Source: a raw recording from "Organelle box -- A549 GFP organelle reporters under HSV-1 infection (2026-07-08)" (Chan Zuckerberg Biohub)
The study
Live A549 human lung adenocarcinoma cells, each well carrying one GFP organelle marker, are filmed uninfected or infected with mCherry-tagged herpes simplex virus 1 at MOI 3, on an Andor Dragonfly spinning-disk confocal.

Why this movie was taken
It is one uninfected control field (well A5) of 14 for this marker, in wells A5 and D5; 21 infected fields come from B5 and C5. It was not chosen for its content and may be uneventful. Top left: GFP-tagged ATP1B3, a plasma membrane marker, as a maximum projection that may not span the cells' whole depth. Top right: label-free phase reconstructed from brightfield, one plane. Bottom left: the virus's mCherry channel, which would fill infected cells, one plane; no virus was added here. Bottom right: Hoechst (DNA), one plane. Seven frames, every 3 h, at 0 to 18 h after virus was added to the infected wells; 0.351 µm per pixel. Cells can move, divide or detach unseen between frames. Fluorescence is reduced in size, with gamma 0.7 and fixed contrast; the brightest parts can saturate. Bleaching, drift and focus are uncorrected. Fields of one well may overlap and are not independent replicates.

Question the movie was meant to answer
Without virus, what do the cells, their ATP1B3 signal and their nuclei look like over 18 h, as a baseline for the infected wells?

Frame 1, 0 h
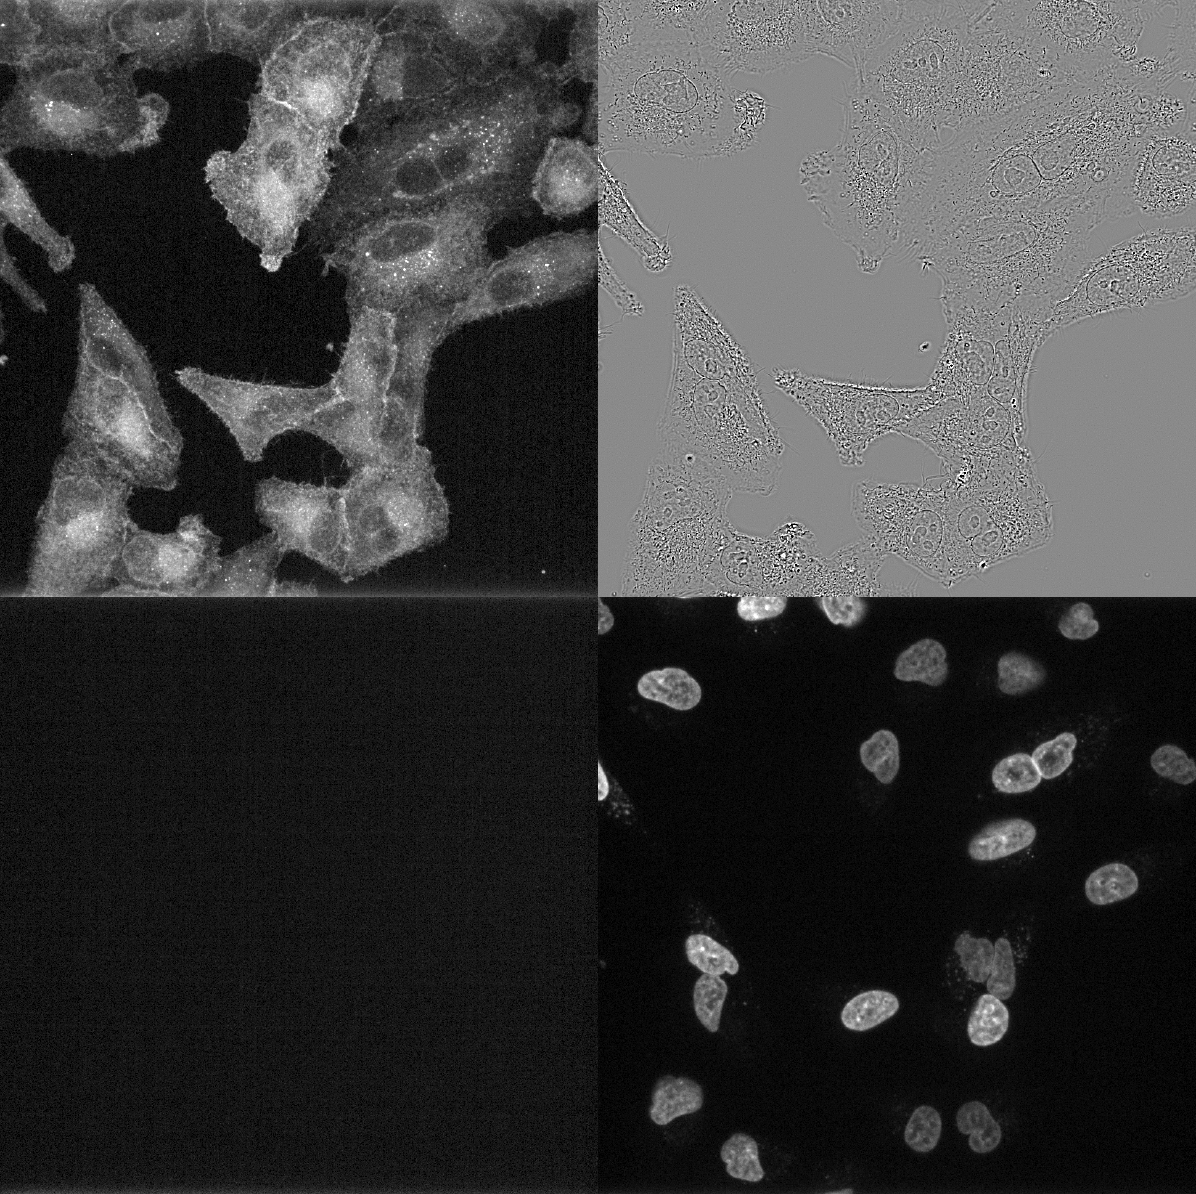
These A549 lung adenocarcinoma cells are spreading, subconfluent and epithelial-derived, and they carry GFP-tagged ATP1B3, the β3 subunit of the Na⁺/K⁺-ATPase. From other work, the β subunit pairs with the catalytic α subunit in the ER and helps it mature and reach the plasma membrane, where the pump exports three Na⁺ for two K⁺ and sustains the ion gradients behind membrane potential and cell volume. HSV-1 remodels membranes and traffic in infected cells, so this uninfected well shows what ATP1B3 and nuclei do without virus.

At 0 h the cells are attached in islands with open substrate between them. ATP1B3 outlines their edges and fine protrusions, and is strongest along some cell-cell contacts, where two membranes abut and stand edge-on. It also forms a juxtanuclear haze, probably Golgi or recycling pools, although thicker cytoplasm in the projection would add to it. Scattered puncta are probably endosomes or lysosomes. Expression varies between neighbours, and nuclei are largely excluded.

Hoechst shows smooth or lobed interphase nuclei with textured chromatin and no clear mitotic figures; one touching pair, within what looks like a single cell, may be binucleate. Phase shows nucleoli and granular cytoplasm, and the mCherry channel is empty, as expected without virus.

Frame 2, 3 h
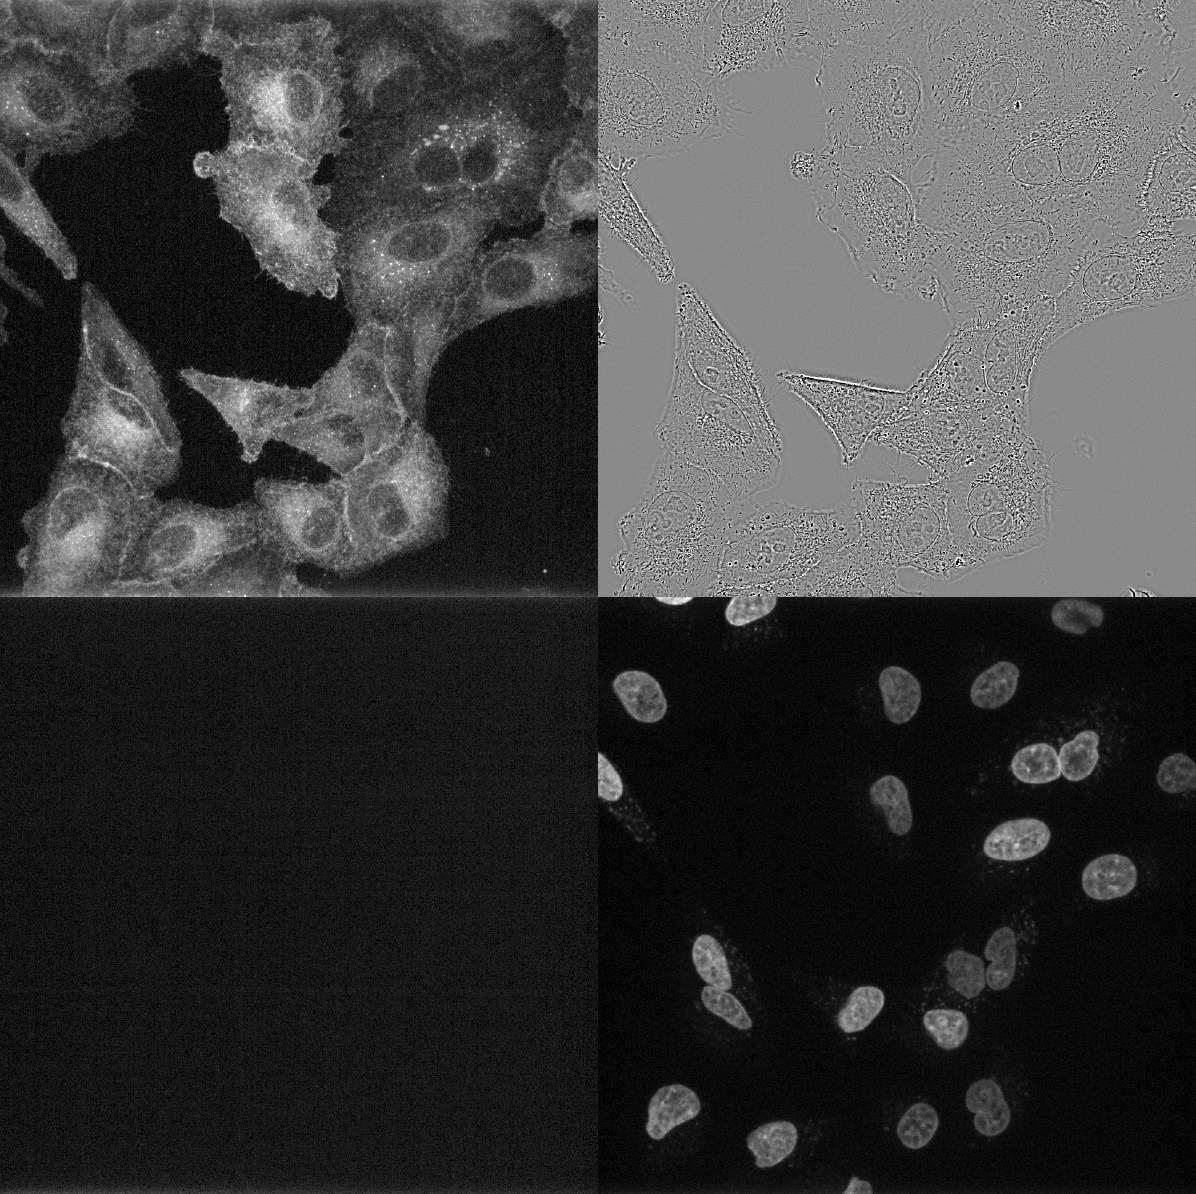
The cells are remodelling their edges and shifting within their islands, as expected of subconfluent A549 cells with free substrate. Near the lower left, a cell that ended in a compact ruffle has flattened and now reaches its neighbour, narrowing the gap between islands. ATP1B3 marks a clearer line where the cell above abuts this group, consistent with membranes meeting edge-on there, though tilt or focus could also sharpen it. Actin-driven protrusion and adhesion turnover probably underlie these changes, but neither is labelled.

The paired nuclei have moved together. ATP1B3 shows only a thin line where they abut, with no border continuing into the cytoplasm on either side, so the line is probably cytoplasm or membrane squeezed between two nuclear envelopes and the cell is probably binucleate. Some ATP1B3 puncta beside them are now larger, perhaps from endosomes or lysosomes fusing or clustering.

Nuclei have turned and changed outline but remain in interphase, with no mitotic figures. Faint cytoplasmic Hoechst dots are easier to see, probably mitochondrial DNA or dye in lysosomes; focus may contribute. Since mCherry remains empty, all this is virus-free baseline.

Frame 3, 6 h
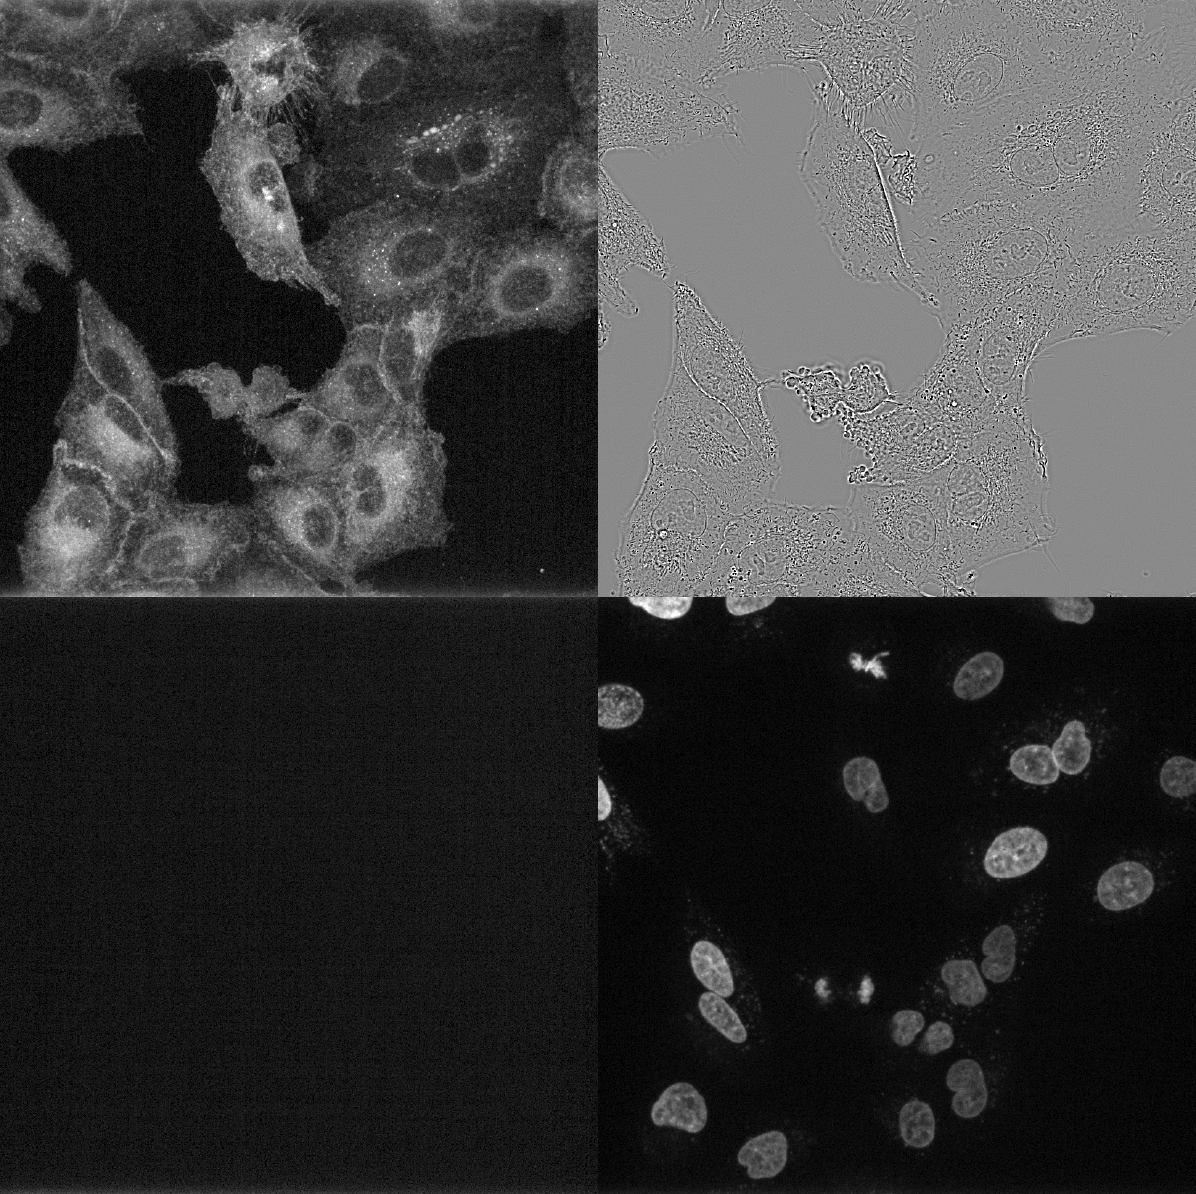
The cells are now cycling: two are caught in overt mitosis, one looks about to enter it, and another has probably just divided. In the upper cell, which was in interphase at 3 h, the nucleus has been replaced by ragged condensed chromosomes, probably in prometaphase or metaphase; one plane cannot show whether the projecting arms are misaligned. The cell has drawn in, leaving spiky ATP1B3-lined fibres that are probably retraction fibres still attached to the substrate. Its stronger signal may reflect membrane gathered over a thicker body rather than more protein.

The triangular cell is in late anaphase or telophase, with two compact chromatin masses in two lobes separated by a furrow, presumably cut by an actomyosin ring. Just beside it, one nucleus has become two smaller ones, most likely daughters of an unseen division. At the upper left, a still-spread cell has finely granular chromatin, unlike the smoother texture elsewhere, so it is probably condensing its chromosomes in prophase.

The elongated cell below the upper mitotic one has gained bright ATP1B3 clumps over its lobed interphase nucleus, perhaps membrane in or above the cleft. In the binucleate cell, large puncta now line one side of the nuclei. mCherry stays empty, so rounding and chromatin condensation here are normal baseline.

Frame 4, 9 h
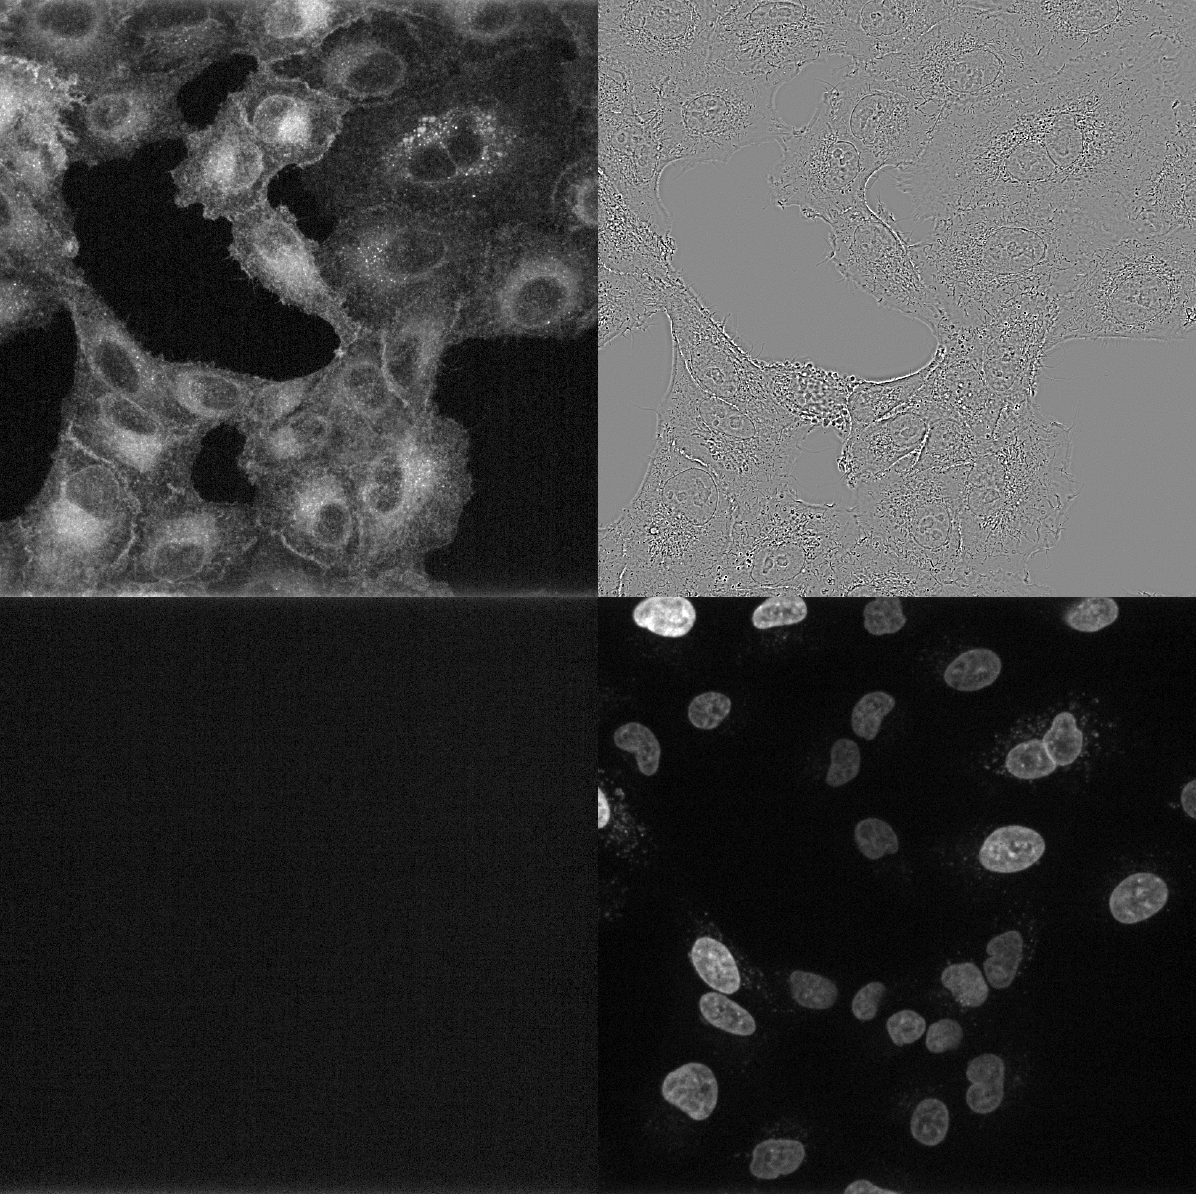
Both mitoses seen at 6 h appear to have finished, and at least one more cell has probably divided unseen. The upper mitotic cell and its elongated neighbour, both rich in ATP1B3, have given way to four spread cells with similarly strong signal. Their small nuclei together carry about the Hoechst signal that the two parents' nuclei had at 3 h, and the nucleus nearest the elongated cell's place has less than half its former signal. So the elongated cell, whose clumps and cleft are gone, most likely divided too; which cells are sisters cannot be told. ATP1B3 is brightest beside these nuclei, perhaps from Golgi reassembly and resumed delivery, though thickness contributes.

The telophase cell's daughters now bridge the two islands, partly enclosing a small patch of bare substrate. Their smooth, concave upper edge suggests actomyosin tension between anchored ends. The small pair nearby has grown and separated slightly, supporting a recent division.

At the upper left, two smaller nuclei have replaced the one with granular chromatin, and their combined Hoechst signal matches its signal, so it probably divided. A cell rich in ATP1B3 has also spread in from the left edge. The binucleate cell keeps its puncta. mCherry remains empty: without virus, rounding is reversible and ends in division.

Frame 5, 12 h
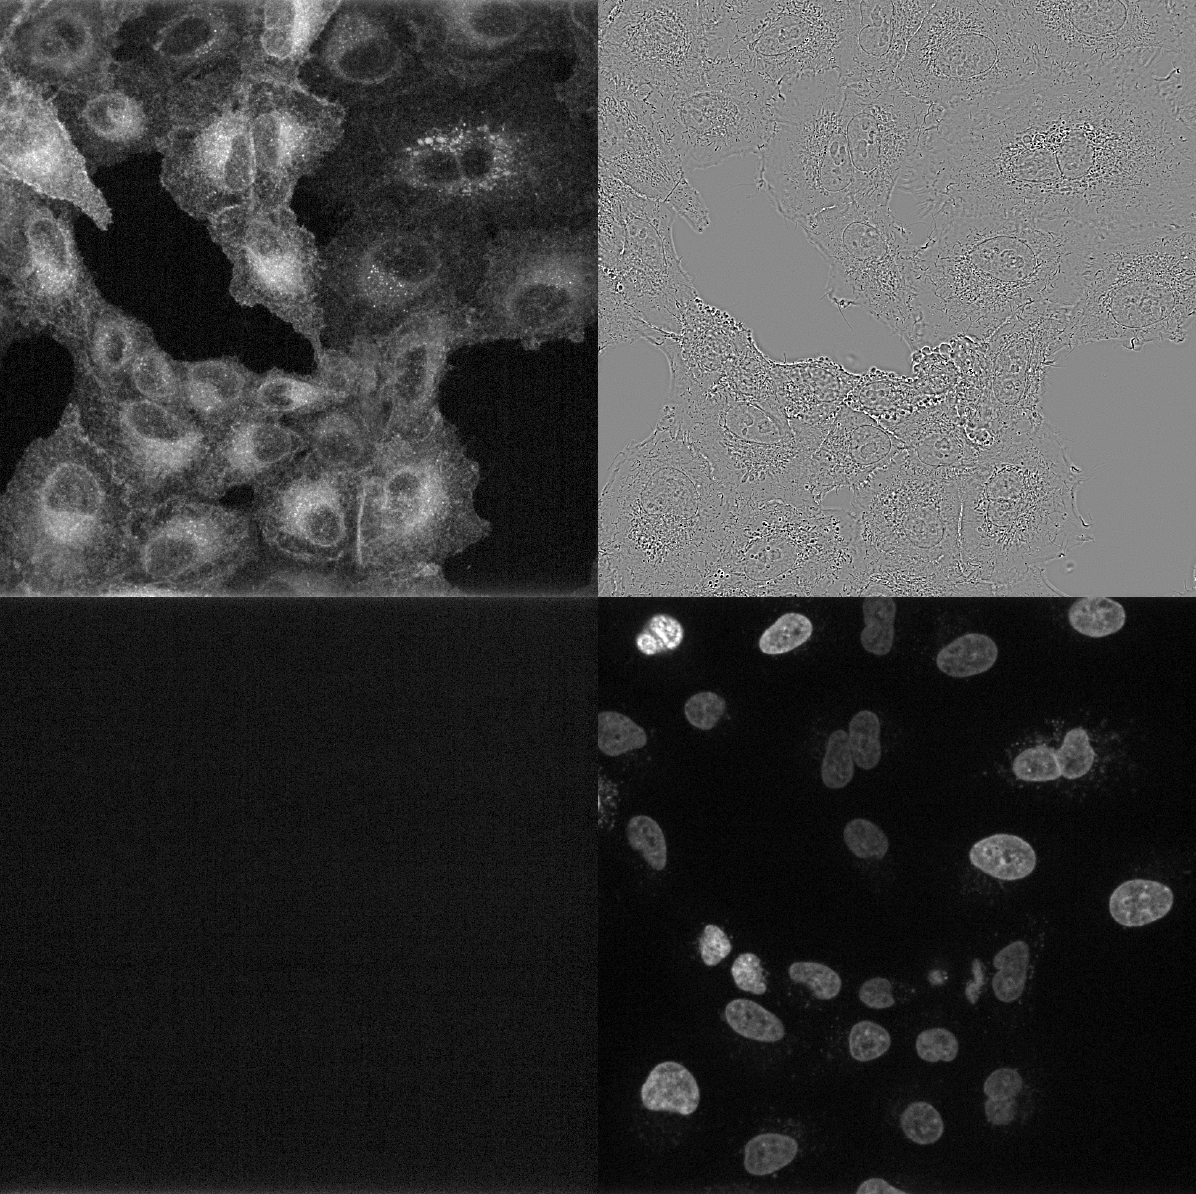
The cells keep dividing and closing gaps. In the lower bridge, one bright oval nucleus has become two smaller, compact ones, each in its own ATP1B3-outlined cell body, and together they carry the parent's Hoechst signal, so a division finished between frames. Farther along the bridge, another nucleus is now an irregular bar and a small separate chromatin mass, within thick, blebbed cells in phase. Late anaphase, with one set partly out of plane, is plausible, but missegregation or early death would look similar.

Two of the four upper ATP1B3-rich cells now lie side by side with a straight ATP1B3 line between them, a contact seen edge-on; they may be sisters or only cousins. A similar line is sharp again between two lower cells that already shared one at 0 and 3 h, so the line's visibility depends on how the contact is tilted as well as on whether it exists. Spreading has nearly closed the small gaps, and a left-hand cell extends a pointed protrusion over bare substrate.

At the top left, a bright nucleus now shows separate lobes with coarse, condensed chromatin although its cell stays spread. It may be entering or leaving mitosis; an abnormal nucleus remains possible. With mCherry empty, even irregular nuclei belong to the baseline.

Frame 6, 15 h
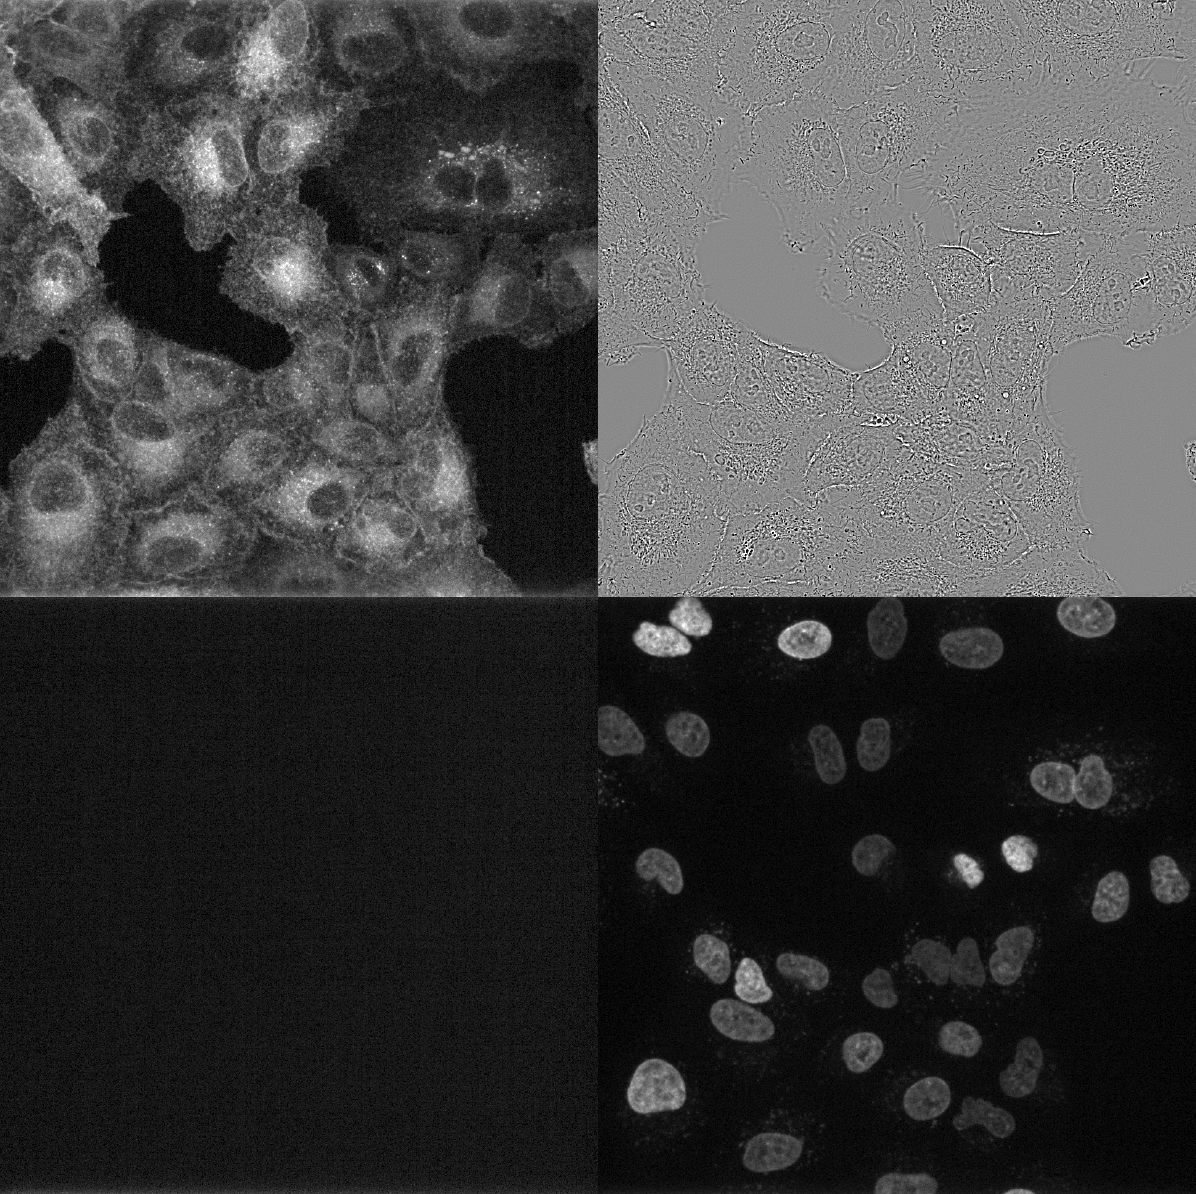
The cells keep dividing, and the epithelial sheet is becoming more crowded. Below the binucleate cell, one large nucleus has given way to two small, bright, compact ones in adjacent cells, most likely early G1 daughters. Both contain bright ATP1B3 puncta, like those around the parent nucleus, so the puncta, probably endosomes or lysosomes, may have been shared out at division. Near the right margin, two nuclei likewise stand where one large nucleus lay. At the lower right, the cell with a bilobed nucleus has been replaced by two cells with ATP1B3 lines between them; one daughter nucleus is deeply lobed, perhaps from imperfect chromosome gathering or nuclear envelope reassembly.

The irregular bar and small chromatin mass in the bridge have been replaced by two decondensed nuclei with an ATP1B3 line between them, in cells that have flattened. This favours late anaphase over death. At the top left, the lobed nucleus is now two separate bright nuclei, with an ATP1B3 line running in between them, so division is likely.

The two upper cells that touched along a straight line at 12 h have parted there, leaving a dim gap, so such contacts can come apart. The cell below them has lost its tapered tail and broadened. The binucleate cell persists, and mCherry remains empty.

